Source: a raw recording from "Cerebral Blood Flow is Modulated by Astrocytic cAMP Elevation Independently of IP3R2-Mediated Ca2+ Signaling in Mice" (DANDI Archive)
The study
The authors ask whether raising cAMP in mouse cortical astrocytes changes blood-vessel diameter, and whether this needs calcium release through the IP3 receptor IP3R2. Astrocytes express bPAC, a bacterial enzyme that makes cAMP under blue light, delivered by AAV. Control mice, IP3R2 knockouts, startle and whisker stimulation are comparisons.

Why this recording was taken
It is one of many, not chosen for its content, in a set following astrocyte cAMP around a blue-light pulse in bPAC and control mice, awake or anaesthetised. Here: female bPAC mouse, 11 weeks, awake; somatosensory cortex from above, one-photon macroscope. Left: Pink Flamindo fluorescence in astrocytes (brighter when cAMP rises; vessels dark; single cells not resolved), fixed contrast. Right: smoothed brightness change from the first 18 s (mid-grey none, white brighter, black dimmer; ±16.6%). Blue light 18.9-19.9 s; the even flash then is light leaking into the camera. Clip 0-119.2 s, 150 frames, 0.8 s apart, each averaging 4 raw frames; an excerpt of a longer recording. Motion and bleaching uncorrected; these and blood volume also alter brightness. Scale unknown; the view may be rotated or mirrored.

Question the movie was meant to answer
Does brightness over the cortex or along vessels change after the blue-light pulse and, if so, in which direction, where, when and for how long?

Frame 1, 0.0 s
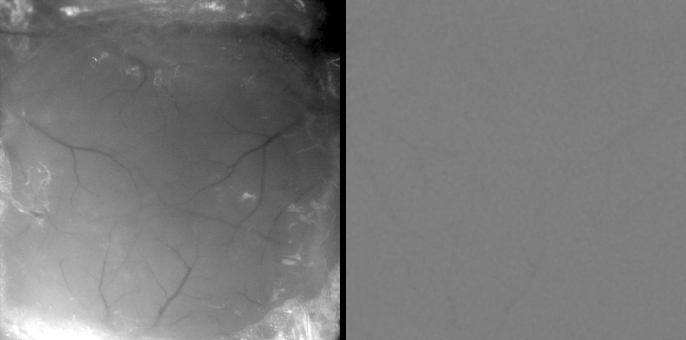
Astrocytes across this awake mouse's somatosensory cortex are at their resting cAMP level, before bPAC has been driven. Pink Flamindo in their cytosol gives a diffuse glow that pools many cells and their fine processes, while branching surface vessels stand out dark, mainly because haemoglobin absorbs light and the vessels hold no sensor. The uneven glow probably mixes differences in sensor expression with illumination and tissue at the window's edges, so it cannot be read as a map of cAMP.

Astrocytes are known to wrap cortical vessels with endfeet, placing their signalling beside the smooth muscle and pericytes that set vessel diameter. Their cAMP normally reflects a balance between adenylyl cyclases, driven for instance by noradrenaline through β-receptors, and breakdown by phosphodiesterases. Here the light pulse should let bPAC make cAMP directly, bypassing those receptors; the test is whether the sensor then brightens, and whether vessels change too.

The change map is almost uniformly neutral, so no region departs clearly from its own baseline average. Faint dark traces along a few vessels could be slight brain movement or small changes in vessel calibre or blood volume, both expected in an awake animal, and are not evidence of a local fall in cAMP.

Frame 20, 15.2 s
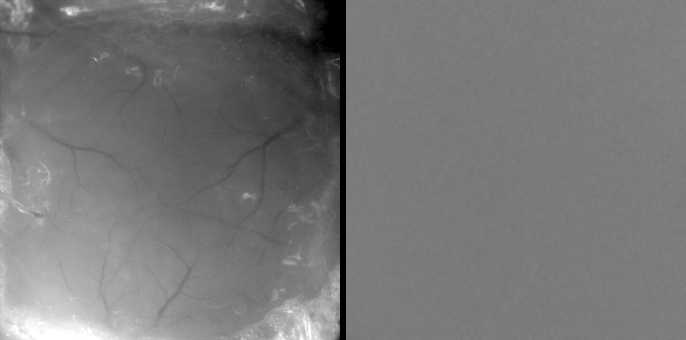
Astrocyte cAMP shows no sustained change before the blue light. Pink Flamindo brightness swings over the whole field together, from about 1.3% below its average at 4.0 s to about 0.7% above it at 9.6 and 12.8 s, with a second dip of 0.9% at 11.2 s, and is near neutral at 15.2 s. No patch of cortex rises or falls on its own. Because these seconds also define the reference, the map can exclude a marked drift within them but says nothing about the absolute resting cAMP level.

The surface vessels take part in the same swings. Around 12.8 s several branches turn brighter than nearby tissue while the tissue itself is up, and the traces have mostly gone by 15.2 s; at the 4.0 s dip they are darker than tissue. That shared direction is what changing blood volume predicts, with less or more haemoglobin absorbing light, and the brain barely shifts sideways here, so movement is a weak explanation. Spontaneous vasomotion and arousal shifts are known in awake cortex, and blood absorption alone is known to produce changes of this kind in activity-independent fluorescence (PMC12119086). An effect of bPAC on tissue or vessels would have to exceed or outlast these swings.

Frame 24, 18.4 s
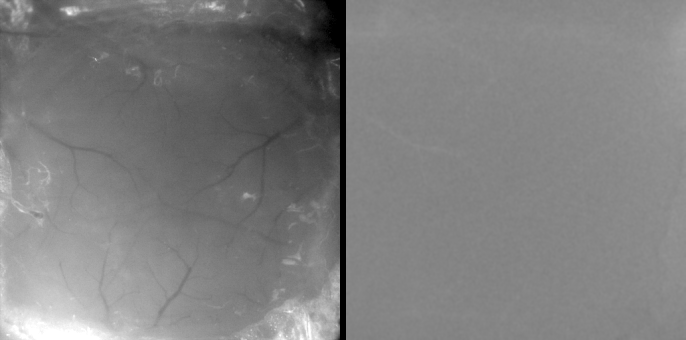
The cortex brightens slightly before bPAC is driven, so this rise cannot be a response to the blue light. From 16.0 s the map sits just above neutral across nearly the whole field and is still there at 18.4 s, about 1% up on average and nearer 1.5% along one edge, with the most at that edge's corner.

A dip in blood volume, with less haemoglobin absorbing light, is the simplest reading, perhaps with an arousal shift. A rise in astrocyte cAMP from noradrenaline is possible but less likely this fast: in other work, stimulating noradrenergic axons for 3-5 s gave no significant Pink Flamindo rise in cortical astrocytes, whereas more than 10 s did (PMC6981284). The stronger change at the window's margin may also involve uneven light or tissue at its edge.

The surface vessels again lean bright, as expected with less blood in the light path. Several branches are brighter than tissue at 16.0 s and most fade over the next second or two, but one large branch stays bright throughout and is strongest at 18.4 s. The branches therefore do not keep step, which fits local calibre changes. The pre-light state is not perfectly flat, and a bPAC effect must clearly exceed this drift.

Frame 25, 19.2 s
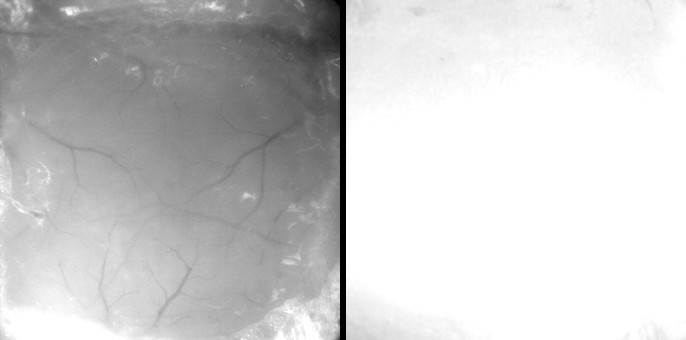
The blue light is now on, so astrocytes expressing bPAC should be starting to make cAMP, but this frame cannot show it. Light leaking into the camera pushes most of the map to its ceiling within one 0.8 s frame, far beyond the roughly one percent pre-light drift. The smaller jump along one margin and at the opposite corner probably reflects uneven light or a different starting brightness there, and does not mark cortex with weaker bPAC.

In bPAC, blue light is absorbed by a flavin, which switches on the attached cyclase. From other work, this activity outlasts the light by seconds, so cAMP could keep building after the pulse, against phosphodiesterase breakdown.

The surface vessels keep their branching pattern, with no obvious calibre change. Fine branches stand out more sharply, probably because haemoglobin absorbs blue light strongly, so this is not evidence of dilation. Any real cAMP or vascular response must be judged once the light is off.

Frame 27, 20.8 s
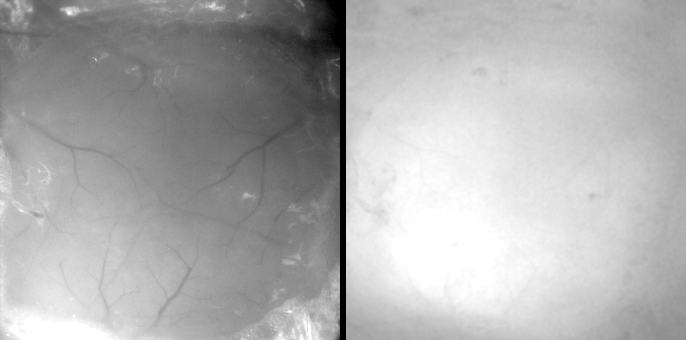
Astrocyte cAMP has probably risen across the cortex by the time the blue light is off, as expected if bPAC has made it and Pink Flamindo is reporting it. At 20.8 s the field is on average 10-11% brighter than baseline, roughly ten times the pre-light swings. One broad patch is at the map's ceiling, about 17% up, with a smaller rise toward the margins. The gradient could reflect where the blue beam, bPAC or the sensor was strongest.

The bright area shrinks between 20.0 and 20.8 s, but this is the last leaked light leaving the picture and not a fall in cAMP: a control mouse given the same pulse still reads about 8% up in mid-field at 20.0 s and only 0.5% at 20.8 s. That also argues against a direct effect of blue light on the sensor as the source of the rise. Pink Flamindo derives from mApple, and a related mApple sensor brightened by blue light returns to baseline within a second (PMC11095934), whereas HeLa cells with Pink Flamindo alone brightened little (PMC5544736).

Surface vessels show no clear calibre change. Darker traces over branches mean that vessels brighten less than the tissue, as expected if they hold no sensor, and do not establish dilation.

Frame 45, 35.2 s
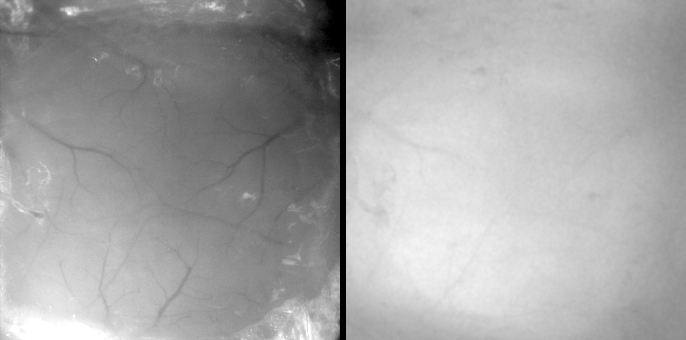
Astrocyte cAMP probably stays raised for at least 15 s after the blue pulse. Pink Flamindo first holds a plateau, about 10-11% over the field and 16-17% in the broad patch until 27.2 s, then drops about 1.6 points over the whole field by 28.8 s, partly recovers at 32.8-33.6 s and stands at 8.7% (patch about 14%) at 35.2 s. There is no spreading front. A control mouse stays within about half a percent of baseline in mid-field over this time, so a slow effect of blue light on the sensor is an unlikely explanation. The plateau fits bPAC activity lingering after light or a sensor near its limit. The step at 27-29 s is too sudden and too uniform to be phosphodiesterase breakdown alone.

Blood is a better candidate for that step: several branches darken beyond their surroundings as the tissue dims and fade as it recovers, as if more haemoglobin absorbs light. The straight branch through the patch becomes clear by 28.0 s and stays dark to 35.2 s. Earlier, at 21.6-23.2 s, other surface branches are briefly at their darkest while the tissue is flat, which could be a short dilation soon after the pulse. Sideways brain movement is too small to explain these. A steady part of the dark traces is expected while sensor-bearing tissue brightens around sensor-free vessels, and other bPAC recordings show it too.

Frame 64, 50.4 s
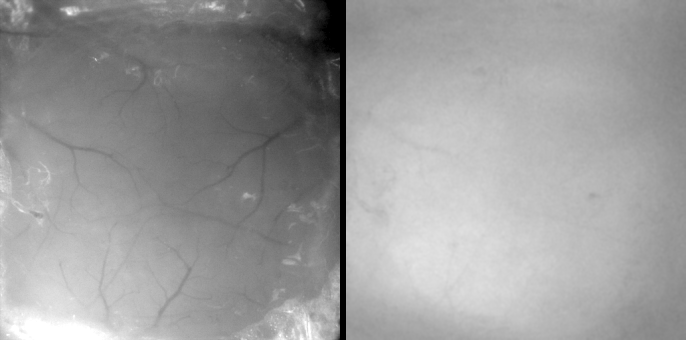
Astrocyte cAMP is probably now falling slowly, as phosphodiesterases break it down faster than fading bPAC activity replaces it. Pink Flamindo brightens from 8.2% at 36.8 s to 9.8% at 40.0 s, then declines with small interruptions to 6.6% at 50.4 s, with the broad patch still about 12% up and one margin within a percent or two of neutral. The pattern over the cortex is almost unchanged while it fades, as expected if cAMP is made and degraded within the lit astrocytes. Bleaching could add a little, but a control mouse loses only about a percent over the whole two minutes, so it cannot explain this fall.

The surface vessels stay darker than nearby tissue, by a varying amount. Traces along one large branch and the straight one are weakest around 40.0 s as the tissue brightens, deepen by 45.6 s and ease slightly by 50.4 s. Blood volume swinging in vessels and tissue together would fit; a very slight shift of the brain at 39-40 s, which also brings out texture at the window's edge, may add to that one event. The persistent part of the darkening is what sensor-free vessels should show inside brightened tissue, so it does not establish sustained dilation.

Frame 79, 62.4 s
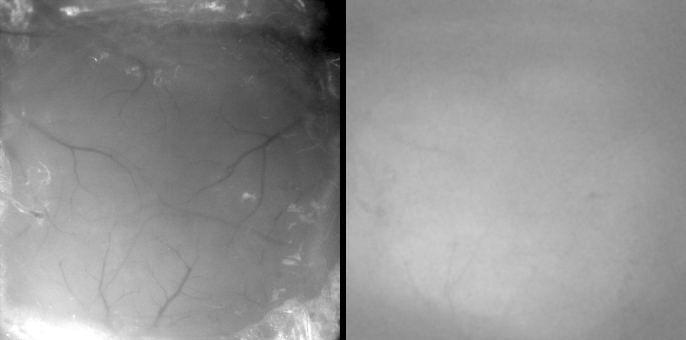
Astrocyte cAMP probably continues its slow fall, with phosphodiesterases now outpacing whatever bPAC activity remains. Pink Flamindo loses about 2% of baseline brightness over these 12 s, yet more than 40 s after the pulse the field is still 4-5% above its pre-light level, with about 9% in the broad patch and only a few percent or less along the margins. The whole field dims together and the patch keeps its position, which fits breakdown within the lit astrocytes rather than cAMP spreading between them. Bleaching may contribute slightly.

The fall is not smooth: the cortex dims to 58.4 s, partly recovers at 60.0-60.8 s and dims again by 62.4 s. One large surface vessel and its side branch follow in step, tracing darker at 58.4 s, almost vanishing at 60.8 s and returning at 62.4 s. The brain barely shifts sideways over these seconds, which strengthens the case for spontaneous swings in blood volume on top of the cAMP signal. The straight vessel and one other branch in the patch follow only weakly and stay darker than tissue throughout, as sensor-free vessels should while the tissue around them is bright. No vessel shows a calibre change that can be separated from this.

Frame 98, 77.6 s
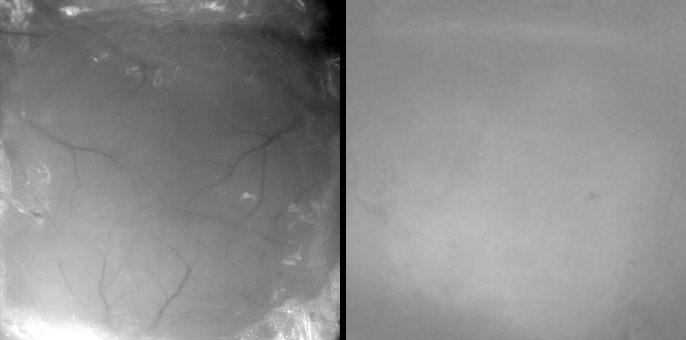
Astrocyte cAMP probably keeps falling towards rest, but no longer at the same pace everywhere. Pink Flamindo rises briefly to 5.8% at 65.6 s and falls back by 67.2 s, a field-wide swing, then slips to about 3.5% at 77.6 s. The patch is still about 7% up and the dimmest margins are close to neutral. Meanwhile the neighbouring cortex under one large surface branch drops from about 6% to 4%, while the opposite side of the field scarcely changes. What remains of the bright area is therefore being lost from one side, and its brightest point lies nearer mid-field. Locally faster phosphodiesterase breakdown, less lingering bPAC or regional blood volume could do this.

Two bright, probably autofluorescent structures, one in the cortex and one at the window's margin, stay darker than their surroundings in the change map, which argues against a uniform change in illumination.

The vessels divide. Several sharp branches turn brighter than nearby tissue at 64.8-65.6 s and again at 70.4 s, the sign expected for narrowing or less blood; most lose this by 75.2 s, while one keeps it. The straight vessel stays darker than tissue throughout. A small shift of the brain at 67-68 s may contribute there, but simple movement would not be expected to split the vessels this way.

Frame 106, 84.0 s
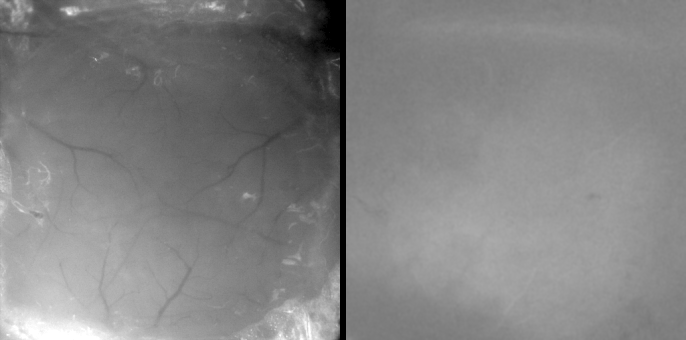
Astrocyte cAMP probably continues towards rest as phosphodiesterases clear what bPAC made, but one region is returning ahead of the others. By 84.0 s, more than a minute after the pulse, Pink Flamindo is about 2% up over the field and about 4% in the original patch. The neighbouring cortex under one large surface branch, which was among the most strongly raised, is down to about 1% and now has a fairly sharp border against the cortex beside it, still about 3% up. The same side of the field shows this earlier fading in a second awake recording from this mouse, so it belongs to the tissue or its labelling, for example different phosphodiesterase activity, bPAC level or blood supply, rather than to chance.

The loss is not smooth: much of it comes between 78.4 and 80.0 s and is about 1% in every region, too abrupt and too uniform for cAMP breakdown alone. Blood volume probably adds to that step, because the straight vessel and a large branch trace darker at 80.0 s and ease by 80.8 s.

Two other surface vessels are brighter than nearby tissue from 80.8 to 84.0 s, most clearly at 81.6 s, as expected if they narrow or hold less blood, while the straight vessel stays dark. Local vasomotion could explain this; a uniform vascular response to the cAMP rise is not evident.

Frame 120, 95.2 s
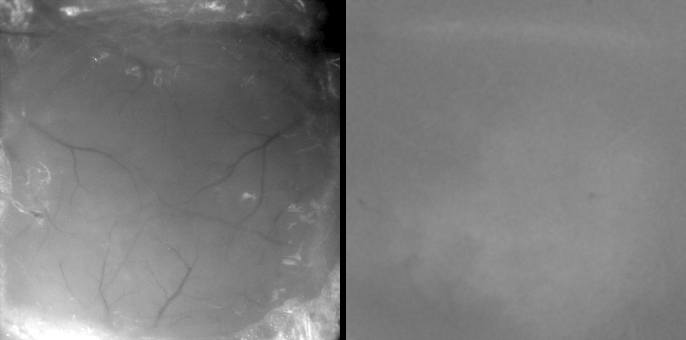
Astrocyte cAMP probably comes close to its resting level here, as phosphodiesterases clear what bPAC made, though not at the same time everywhere. Pink Flamindo falls from about 1.5% over the field to about zero at 95.2 s, about 75 s after the pulse. The original patch is only about 1% up, the cortex beside it under the large branch is already nearly 1% below baseline, and the brightest remainder, about 2% up, now lies across the field from where the response was strongest. Nothing travels outward: that side has also been dimming, only more slowly. What is left is close to the pre-light drift, and bleaching could hide a small remaining signal or exaggerate the fall. The receding edge is mottled, as if small territories return at different times.

Three separate surface branches trace brighter than nearby tissue at 85.6 s, weaken or vanish at 88.0 s as the cortex dims, return from 89.6 to 93.6 s and are weaker at 95.2 s. Shared narrowing or loss of blood, perhaps with arousal, would fit, and movement is very small. The straight vessel does not join them and stays slightly darker than tissue. The on-off pattern does not establish sustained constriction.

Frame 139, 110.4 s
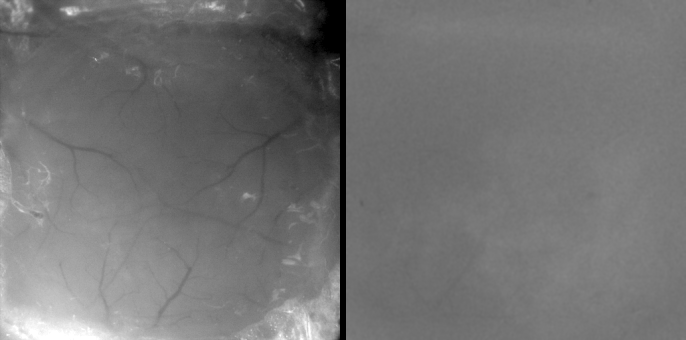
Astrocyte cAMP has probably returned close to rest about 90 s after the pulse, though this frame cannot fix the level exactly. At 110.4 s Pink Flamindo is about 1.3% below its pre-light level over the field. The original patch and the cortex beside it are about 2% below, and only the opposite side, which has been dimming more slowly, is within about half a percent of baseline. An undershoot of this size is not evidence that phosphodiesterases have driven cAMP below rest: a control mouse also ends about 1% low and this mouse under anaesthesia about 2% low, as bleaching or more blood would produce. That the undershoot is deepest where the response was strongest remains unexplained; regional blood volume is one possibility.

The decline is interrupted by swings that vessels and tissue share. Several surface branches trace brighter at 100.0 s, then the whole cortex drops about 2% by 101.6 s and those traces are lost, one large branch turning dark. At least four branches are brighter at 105.6 s as the tissue partly recovers; they fade by 110.4 s, when the straight vessel returns faintly dark. Field-wide swings in blood volume, perhaps from vasomotion or arousal, would explain this pairing. They continue after most of the cAMP signal has gone and reverse sign, so no sustained vessel response is established.

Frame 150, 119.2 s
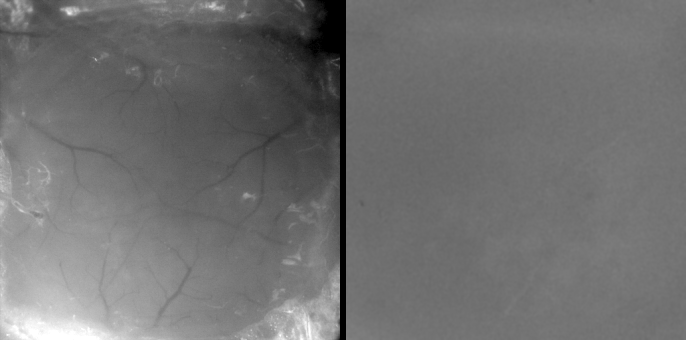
Astrocyte cAMP has probably settled near rest almost 100 s after the pulse, with no sign of a second rise. Pink Flamindo slips about another half percent, leaving the cortex on average about 2% below its pre-light level. The former bright patch is now slightly dimmer than the rest, and the least dim cortex lies on the opposite side of the field, still within about 1-1.5% of baseline. A deficit this late fits bleaching or more blood at least as well as cAMP falling below rest.

Two large surface vessels trace faintly brighter at 112.0-113.6 s, weaken at 115.2-116.0 s as the tissue dims and regain it by 117.6 s, when the tissue does not recover with them. Repeated narrowing or loss of blood would fit.

Overall, this recording shows a broad brightening after the pulse that fades over roughly 70-90 s, consistent with bPAC-made cAMP being degraded. It fades in place for about 45 s, then unevenly, the most strongly raised side returning first. A control mouse shows no comparable rise, so the light alone is an unlikely cause. Vessels were darker than tissue while the signal was high, as sensor-free vessels should be, and no sustained calibre change can be separated from that.

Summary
Astrocytes expressing bPAC make cAMP when lit, and phosphodiesterases break it down. Pink Flamindo pools this over many cells around sensor-free vessels darkened by haemoglobin. Before the pulse the whole cortex swung by about a percent, vessels with it. During the light, leaked light obscured the sensor (19.2 s, with a remnant at 20.0 s). At 20.8 s the field averaged 10-11% above baseline and one broad patch about 17%. This held to 27.2 s, then stepped down: 8.7% (patch 14%) at 35.2 s, 6.6% (12%) at 50.4 s, 3.5% (7%) at 77.6 s, 1.8% (4%) at 84.0 s, about zero at 95.2 s and 2% below at 119.2 s. The signal faded in place to about 62 s. After that the most strongly raised side of the cortex dimmed faster, and the last brightness lay on the opposite side, without a travelling front. Surface vessels were mostly darker than tissue while the signal was high, then often brighter, with swings shared with the tissue that probably reflect blood volume.

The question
Largely answered for the cortex. It brightens after the pulse, most in one patch and least at the margins, already by 20.8 s, for roughly 70-90 s depending on place (20.8, 50.4 and 84.0 s against 0.0 and 119.2 s). The onset is hidden by leaked light. One control mouse given the same pulse is within half a percent of baseline in mid-field at 20.8 s and rises only briefly later, by less than 2%; three other recordings from bPAC mice awake with the same pulse, one from this mouse, brighten similarly. A rise in astrocyte cAMP is therefore the best explanation; bleaching and blood volume blur the endpoint. Along vessels, traces are darker than tissue until about 63 s (30.4, 50.4, 58.4 s), and several branches are often brighter later (84.0, 105.6, 119.2 s). The dark phase appears in every bPAC recording examined and not in the control, so it follows the cAMP signal, but vessels without sensor inside brightening tissue would look the same. No sustained diameter change is established.

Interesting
1. The signal holds near its peak for about 7 s, stays within about 20% of it to 40 s, then falls almost steadily rather than fastest at first. Lingering bPAC activity, saturated phosphodiesterase or a saturated sensor could do this. In this mouse under anaesthesia, a shorter pulse gave a rise that built up over several seconds and was gone by about 55 s. I am confident of the shape, not the cause. Graded pulses in one state and a phosphodiesterase inhibitor would separate them.

2. The cortex does not recover uniformly. The side that rose most falls first from about 65 s, with a fairly sharp border by 84.0 s, so the late pattern no longer resembles the early one. A second awake recording from this mouse repeats it closely. I am confident of the pattern; regional phosphodiesterase, bPAC level or blood supply are guesses. Blood-volume imaging and bPAC histology would test them.

3. Vessel traces are dark early and bright late. Sensor-free vessels explain most of the dark phase, but not the deeper darkening of several branches at 21.6-23.2 s, nor bright traces at 80.8-84.0 s with tissue still raised, while one straight vessel stays dark. Brief dilation then narrowing of some vessels is possible; confidence is low. A vessel dye with diameter measurements, in bPAC and control mice, would test it.

